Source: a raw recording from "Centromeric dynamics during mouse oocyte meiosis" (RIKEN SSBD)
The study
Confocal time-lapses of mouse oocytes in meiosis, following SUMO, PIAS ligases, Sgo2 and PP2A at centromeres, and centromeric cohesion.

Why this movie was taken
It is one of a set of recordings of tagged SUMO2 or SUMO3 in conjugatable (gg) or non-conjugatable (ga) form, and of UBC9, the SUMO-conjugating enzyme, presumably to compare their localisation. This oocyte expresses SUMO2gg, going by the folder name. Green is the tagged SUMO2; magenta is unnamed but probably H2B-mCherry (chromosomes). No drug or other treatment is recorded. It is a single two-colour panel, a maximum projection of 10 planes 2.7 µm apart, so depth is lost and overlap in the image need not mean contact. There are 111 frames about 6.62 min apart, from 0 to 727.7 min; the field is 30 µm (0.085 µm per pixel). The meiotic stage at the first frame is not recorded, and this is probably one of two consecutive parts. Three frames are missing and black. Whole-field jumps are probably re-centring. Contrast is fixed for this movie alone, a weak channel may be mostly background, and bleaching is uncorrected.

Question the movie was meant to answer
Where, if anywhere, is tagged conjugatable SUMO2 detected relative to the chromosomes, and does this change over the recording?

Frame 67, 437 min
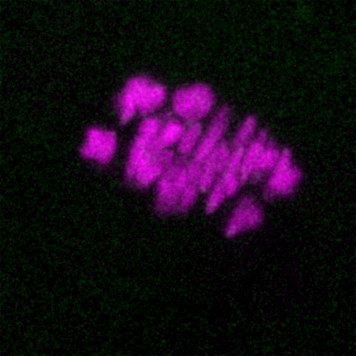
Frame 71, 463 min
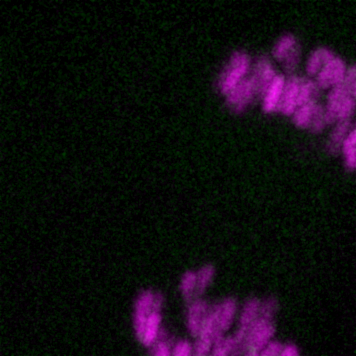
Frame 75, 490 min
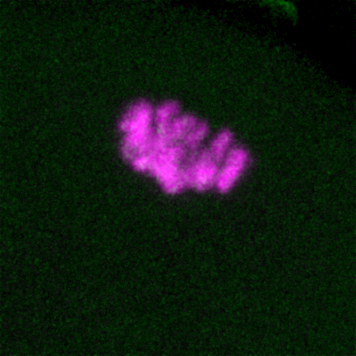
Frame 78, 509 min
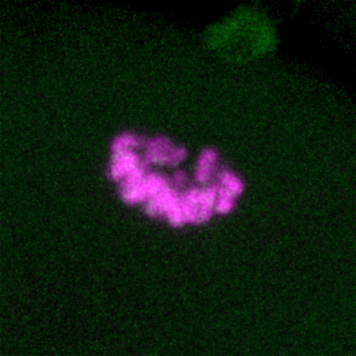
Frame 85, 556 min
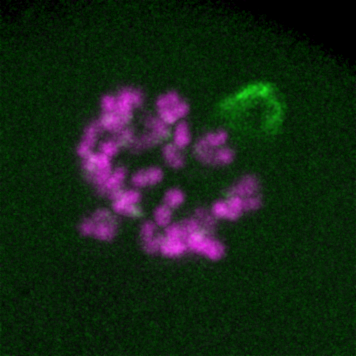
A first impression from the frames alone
Chromosomal SUMO2 changes from a broad coat to about one focus per chromosome, then fades as congression starts. Seen: SUMO2 reaches nearly twice the adjacent cytoplasm on the chromosomes around 496-516 min. It then resolves from 529 min into about 13-16 foci, often at inner ends or where lobes meet, and most are lost by 576-582 min while the cytoplasmic signal is steady. Inference: SUMO2 modification may be removed from arms first and kept briefly at pericentromeres while new kinetochore attachments form. Established: PIAS ligases and Sgo2-PP2A at centromeres are the study's subjects, but none is labelled here.

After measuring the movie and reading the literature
SUMO shrinks from whole chromosomes to spots
In one mouse egg filmed just after its first meiotic division, the protein tag SUMO2 first coats the chromosomes, then concentrates into bright spots while dimming elsewhere, and about half an hour later nearly all the spots are gone.

Limits first: this transition was seen in one of one conjugatable-SUMO2 oocyte. There is no centromere marker, no position test against chance, no perturbation and no z-stack.

In this oocyte tagged SUMO2 is barely above background on chromosomes for most of meiosis I, with dim dots in late metaphase and anaphase I (frames 67-73). After anaphase the retained set carries a broad coat, twice the nearby cytoplasm at 496-509 min and closely following chromatin (correlation 0.76-0.84). By 542-549 min there are 12-19 foci, depending on threshold, and none in the cytoplasmic ring. By 576-582 min about four remain.

Does a spreading mass simply unmask foci? Partly, perhaps: 20-25 maxima already lie in the coat, area grows 1.6-fold, and total excess at frame 83 equals that at frame 78. But raw focal signal rises from 60 to 79 by frame 81, and the median signal per H2B falls 2.5-fold by frame 84. The contrast is therefore probably real, while removal from arms and relocation to foci cannot be separated. After frame 83 there is net loss, with cytoplasm and H2B nearly steady. The decline is not smooth: focal signal rises again at frame 87, beside a bright green body, and some chromosomal excess returns by frame 98.

Could the maximum projection make this? It drops depth, hides overlap and inflates integrated signal as chromosomes separate, so counts and totals are approximate. It would not by itself brighten foci or erase them while H2B persists. Contrast scaling and gamma make fold-changes relative. The initial rise is confounded by increasing cytoplasmic green as the chromosomes approach the cortex. One frame within the change is black.

One of one non-conjugatable SUMO3 oocyte in telophase I has neither coat nor foci, arguing against bleed-through, though it is another paralogue with noisier green. The second SUMO2gg oocyte never divides. Its early chromosomal signal fades in prometaphase I, but bright and median signal fall nearly together, and SUMO2 is strong again later. It does not repeat the sequence.

By eye many foci lie where lobes meet or at tips, as pericentromeres of telocentric chromosomes would. That identity, the enzyme responsible and any role in kinetochore attachment are untested. SUMO/PML-like bodies remain a rival (PMC9194678).

The nearest paper opened, PMC12436617, cites Ding et al. 2018, probably the source, for a post-anaphase SUMO pathway preserving pericentromeric cohesion. That paper could not be read; by its name this movie is in its Figure S1C. Only the order coat, foci, loss might be new. A centromere marker in several dividing oocytes would decide.

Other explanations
1. Spreading of a compact mass unmasks foci already there (about 20% as the whole story). For: foci seen in anaphase I; 20-25 maxima within the coat; area grows about 1.6-fold f78-83 and total excess does not fall. Against: raw focal excess rises 60 to 79, and median excess per H2B falls 2.5-fold by f84.
2. Relocation of SUMO conjugates to the foci rather than arm removal (open). For: total excess f78 and f83 are equal (231k, 236k). Projection sums cannot decide.
3. Focus/depth change (about 5%). For: cytoplasmic green rises strongly until telophase; chromosomes spread in depth afterwards. Against: over f83-92 cytoplasm is 34.8-39.2 and median H2B 111-128 while foci vanish.
4. Bleed-through or passive trapping (<5%). Against: H2B stays bright; 1 of 1 SUMO3ga telophase has no coat.
5. SUMO/PML-like bodies or tag aggregates on chromatin (about 20%). For: PML co-localises with SUMO around MII chromosomes (PMC9194678); L25 has bright dots at chromosome edges; a bright green body abuts this set. Against: none in the cytoplasmic ring at f83-84.
6. Competition with that bright body, which brightens as foci fade (about 5%). Not tested.

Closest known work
Nearest opened: PMC12436617 (passages), citing the probable source for SUMO/PIAS-dependent pericentromeric cohesion after anaphase I: same interval, but function, not SUMO localisation over time. Left as possibly new: the live sequence coat, foci, loss, unless the unread source describes it.
PMC8206635 (review passages): cites Feitosa 2018 for SUMO2/3 at the centromeric region at MI and MII; same region, not this transition. Feitosa PMC5805567: attempted, not open.
PMC11496499 (passages): fixed mouse oocytes, SUMO-2/3 on chromosomes in anaphase I and on arms at MII; the latter disagrees with the low signal here at f93-111.
PMC9194678 (passages): SUMO at pericentromeric heterochromatin of growing oocytes and around MII chromosomes; no MI-MII time course.
PMC4268692 (passages): C. elegans mitosis, SUMO rises in metaphase and drops in anaphase; opposite timing.
PMC9913629 (abstract only): human Aurora B-SUMO at centromeres in early mitosis.
PMC9656630, PMC8629431, PMC7072534 (opened): nothing relevant to SUMO in returned passages.

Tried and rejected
Chromosome/cytoplasm ratio as main measure: unsafe before f73 and in L25 f70-86, where cytoplasm is near the clipped floor; replaced by excess per H2B. Maxima as chromosome counts: threshold-dependent and projected. L25 as replicate: stays in meiosis I and does not show arm-first order. My earlier reading that L25 shows M-phase entry clears SUMO: withdrawn as a rule, since signal is strong again late in that oocyte. SUMO2ga L2 as a clean telophase control: abnormal division. 2_L21 and 2_L18: early stages only, low green after f4-5 in that display. H2B rank at foci (0.65-0.79, f81-87): uninformative, maxima avoid mask edges. Refocusing test: at metaphase II (f93-111) sampled frames give 0-2 maxima at 6 SD, with faint spots near f96-100, and some excess returns at f98. Not run: random-placement test of foci; simulation of a spreading coat.

